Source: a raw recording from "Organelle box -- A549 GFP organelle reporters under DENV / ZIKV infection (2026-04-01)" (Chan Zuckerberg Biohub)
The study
Live A549 human lung adenocarcinoma cells, each well carrying one GFP-tagged organelle marker, were imaged every 6 h on a spinning-disk confocal after dengue virus, Zika virus or no virus. The collection allows organelles to be compared across these conditions, with two replicate wells each.

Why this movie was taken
It is one of 18 dengue fields with this marker (wells A3 and A4); this field is from well A3 and was not chosen for what it shows. Left: GFP-SEC61B, marking endoplasmic reticulum, as a maximum projection that may not span the cells' whole depth; gamma 0.7, fixed contrast, brightest parts can saturate. Right: label-free phase, one plane, reconstructed from brightfield. Four frames, at 0, 6, 12 and 18 h after the first; filming began a few hours after virus was added, exact delay and dose not given. Scale 0.352 µm per pixel. No channel reports which cells are infected, and the machine-predicted nucleus and membrane channels are not shown. No correction for bleaching, drift or focus was added. Cells can move, divide or detach unseen between frames.

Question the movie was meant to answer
In a well given dengue virus, do the distribution and brightness of the ER marker, and the cells' shape and number, change or stay the same over 18 h?

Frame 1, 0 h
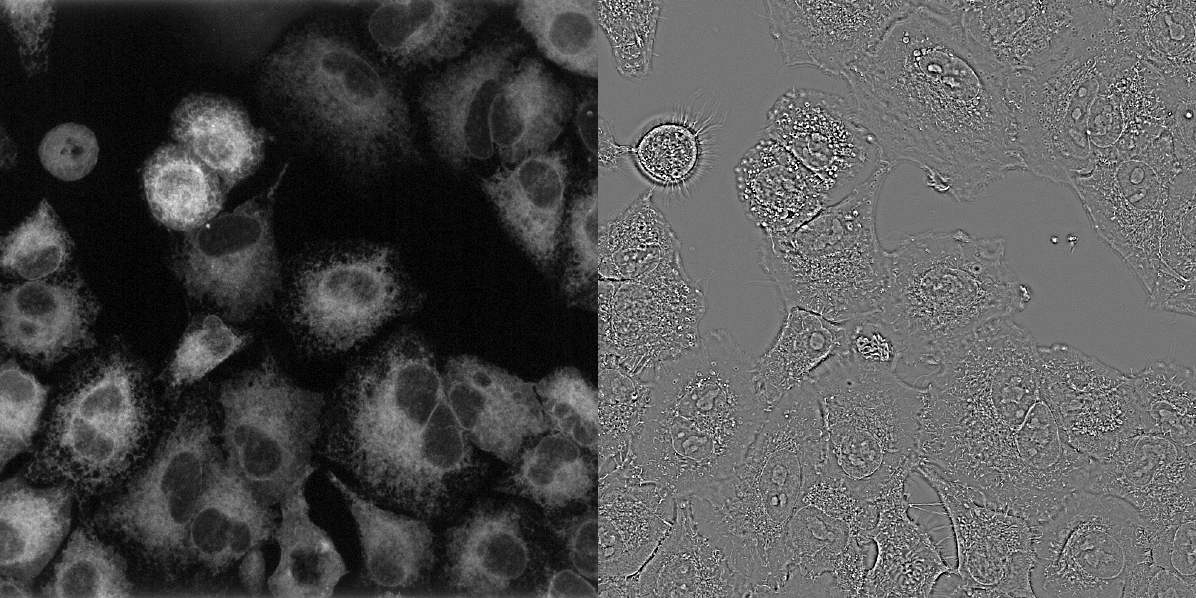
These A549 lung epithelial cells carry GFP on SEC61B, a subunit of the Sec61 channel that threads new proteins into or across the ER membrane. The marker therefore outlines the ER and the nuclear envelope continuous with it. Work elsewhere shows that dengue depends on this organelle: its polyprotein is made and inserted at the ER, its RNA is copied in pockets of remodelled ER membrane, and new virions bud into the lumen. The experiment asks whether that use visibly reorganises the ER or costs cells over 18 h.

At this first time point, most cells are attached and well spread, in a broken monolayer with open gaps. Their ER is dense near the nucleus and loosens into a lacy network at the edge, with thin rims around dark nuclei. In most cells it is already heavier on one flank of the nucleus, as in uninfected wells of this experiment, so lopsided ER is ordinary here. One rounded cell is held by radiating retraction fibres and has diffuse ER without a clear nuclear rim, so it is probably in mitosis; a second, partly retracted cell with a dark, rimless patch instead of a nucleus may be too. Two touching, compact, granular cells are much brighter than the rest; they may be recent daughters, thicker cells, high expressers or stressed cells. Marker level already differs between neighbours, and a bright perinuclear ER is normal, so neither identifies infection. A small granular body lacking ER signal may be a cell remnant.

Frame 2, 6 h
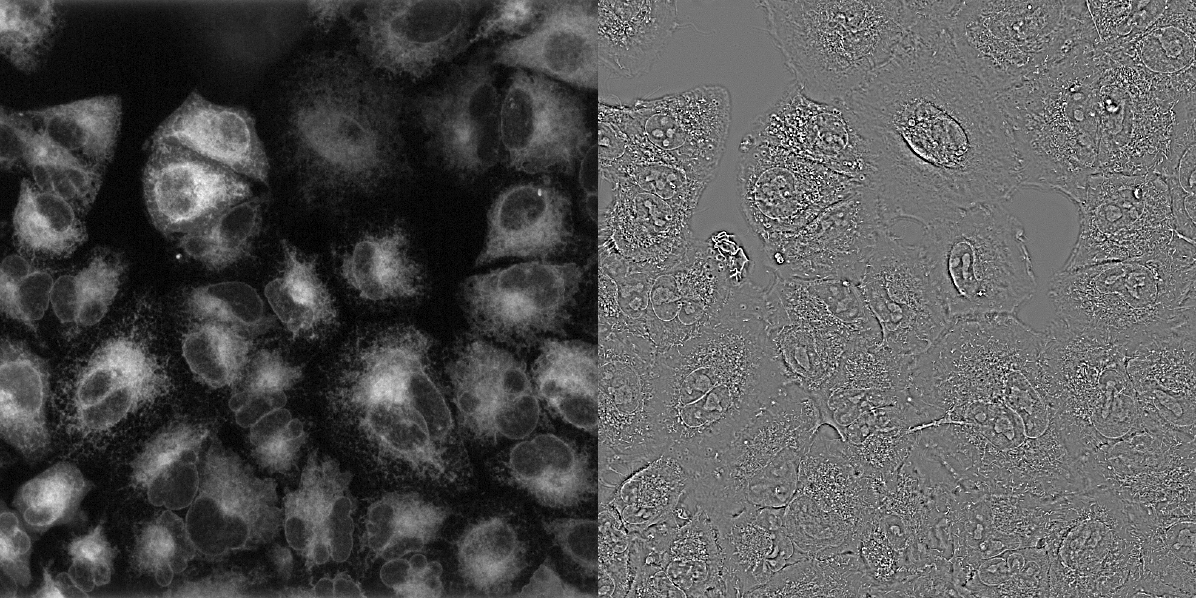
The cells survive and fill in the monolayer, while some draw the ER beside the nucleus into a denser mass. Lopsided ER was already common at 0 h and became only slightly more so; what is new is density, with about a dozen cells outside the bright pair now holding a concentrated ER mass, against about one before. One binucleate cell shows the change directly: its ER lay all round its paired nuclei and is now massed largely on one side of them, with a lacy edge still extending outward. Another dengue field of this experiment gains such masses over the same interval, whereas two uninfected fields gain few or none, so early infection probably contributes; Zika and West Nile virus are reported to gather modified ER at the microtubule-organising centre in A549 cells (PMC13288479). Indented and lobed nuclei facing the ER are also frequent in the uninfected wells, so nuclear shape is no sign of infection.

Gaps have narrowed from about 15% to 5% of the field through spreading, with immigration or division possibly adding cells; uninfected cells close gaps too. The rounded cell is no longer at its position; it probably divided and its daughters respread, unseen. The bright pair has flattened yet stays bright with clear nuclear rims, favouring high marker expression over rounding or lethal stress. No widespread cell loss is evident.

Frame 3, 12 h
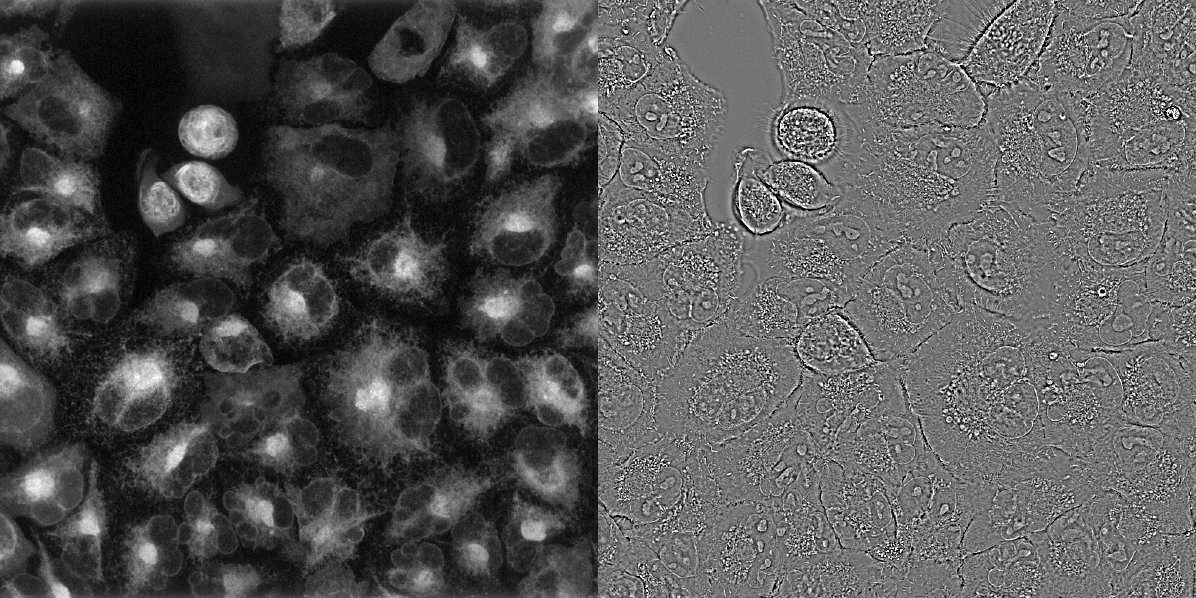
Most cells have now condensed part of their ER into a compact, very bright body beside the nucleus, often seated in its indentation, while the lacy peripheral network and thin envelope rims usually persist. About 32 bodies lie outside the bright group, against about a dozen broader masses at 6 h. Another dengue field shows the same rise and two uninfected fields do not, so crowding, migration or marker-driven membrane stacking alone are weak explanations. In other work flaviviruses build perinuclear compartments of vesicle packets, where RNA is copied, and convoluted membranes (PMC6539296), so these bodies are probably forming replication sites; an infection-driven stress response could add to them. At least two spread cells instead have a nearly even ER signal reaching the cell border, with only a faint focus. They could be uninfected, earlier or later in infection.

Cells are still entering division: one at the field edge has retracted on fibres around a dark, rimless patch that is probably its chromosomes, and another, with an ER body, has rounded partly. Where the bright pair lay, three compact bright cells now sit: one round, two small and tapered with ER tight around their nuclei. One of the pair may have divided while the other rounded for mitosis, though stress-induced rounding is possible. The monolayer has closed further, without widespread loss.

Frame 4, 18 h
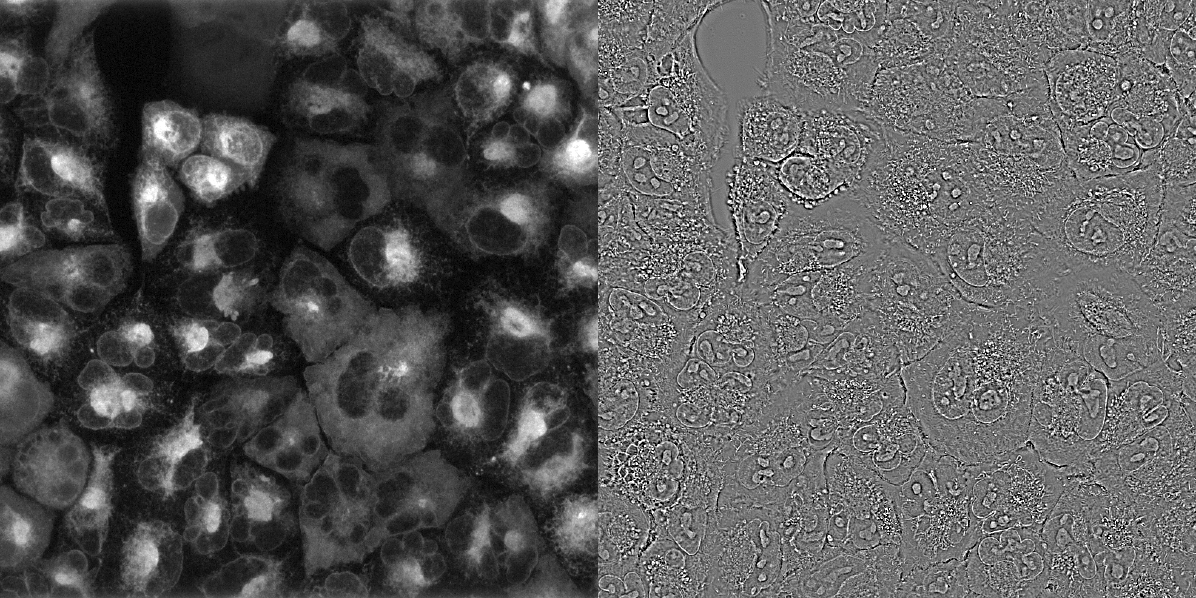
A second form of the ER marker has spread. From a few cells at 12 h to roughly ten of about 60, GFP-SEC61B has lost its lacy pattern and spreads evenly to sharp cell borders, while the nuclei stay darker. The large binucleate cell near the centre shows the switch: at 12 h it had a ragged, lacy edge and a big perinuclear body, and apparently the same cell is now even, with only a small broken focus. In this cell, the even state thus follows body formation. Another dengue field of this well also has such cells, but some strongly expressing uninfected cells look nearly as smooth, so it is the change within a cell that matters. Late infection could be breaking the ER into elements, or flattening it into sheets, too fine to resolve, or releasing the marker into cytosol; stress is an alternative.

Most other cells keep compact bodies, about as many as at 12 h, often against deeply lobed nuclei. At least two bodies are now rings with a darker core, resembling the ring-shaped viral compartment that Zika and dengue build from ER around the centrosome region in other cells (PMC8699624).

Four flattened bright cells occupy the trio's place, so the round one probably divided. Each has ER massed near its nucleus. Where a body-bearing cell had partly rounded, two small cells with bodies now lie, probably its daughters. Open gap is down to about 1% of the field and the even cells remain attached: reorganisation without widespread loss by 18 h.

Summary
A549 cells keep SEC61B in one continuous membrane system, the nuclear envelope plus peripheral ER, where secretory and membrane proteins are made. Dengue is known to translate, copy its RNA and assemble there. At 0 h the ER thinned from a perinuclear region, usually heavier on one flank, into peripheral lace, much as in uninfected wells. By 6 h about a dozen cells had drawn it into a denser mass. By 12 h most held a compact bright body, probably a forming viral replication region, usually with the lace persisting. At 18 h such bodies remained common, at least two of them ring-shaped, while a minority of cells, a few at 12 h and about ten at 18 h, showed marker spread evenly to their borders. A large central cell apparently went from lace plus body to this even state. Meanwhile cells spread over most gaps, some probably divided, and the bright pair became three and then four cells, probably by division.

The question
Largely answered for distribution. Outside the bright group, dense ER foci number about 1, 12, 32 and 32 at the four times. Over all cells, foci rise from 6 to 36 here and from 3 to 31 in a dengue field from the second well, while one field from each uninfected well stays at 6 or fewer. The compaction therefore goes with dengue, though no channel shows which cells are infected and fields are few. Brightness rises locally, to saturation in some bodies. Mean field signal rises about 1.4-fold, but uninfected fields rise similarly as cells fill them, so more marker per cell is not shown. Cell number roughly doubles by eye (about 34 to 62) and open gaps fall from about 15% to 1%, without widespread loss; uninfected fields fill too. Lobed nuclei are frequent in uninfected wells, so shape gives no clear dengue effect. Division, immigration and unseen loss cannot be fully separated at 6 h intervals.

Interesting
1. In even cells the nuclei stay darker: in the central cell nuclear signal is about half that of the cytoplasm, including any ER above and below. Freed GFP is small enough to enter nuclei, so this argues against simple release of GFP into the cytosol. Unresolved ER fragments or sheets, or a GFP fragment held outside the nucleus, fit better. Moderately sure; test with super-resolution or electron microscopy, a second ER marker and a GFP blot.

2. Ring-shaped bodies resemble the toroidal compartment built by Zika and dengue 2, which in Zika forms around the centrosome and sits against a bean-shaped nucleus (PMC8699624); that work saw mature dengue compartments only at 48 h, so these form early. Here nuclei are lobed without virus too, so the body may settle into an existing hollow as well as press on the nucleus. Low to moderate confidence; test with centrosome, tubulin and double-stranded RNA labels, and frequent imaging of infected and uninfected cells.

3. Several even cells at 18 h touch one another, near and below the centre. This could reflect local viral spread, related cells or shared stress. Low confidence from one field; test by staining for NS3 or double-stranded RNA, tracking lineages and measuring clustering across fields.

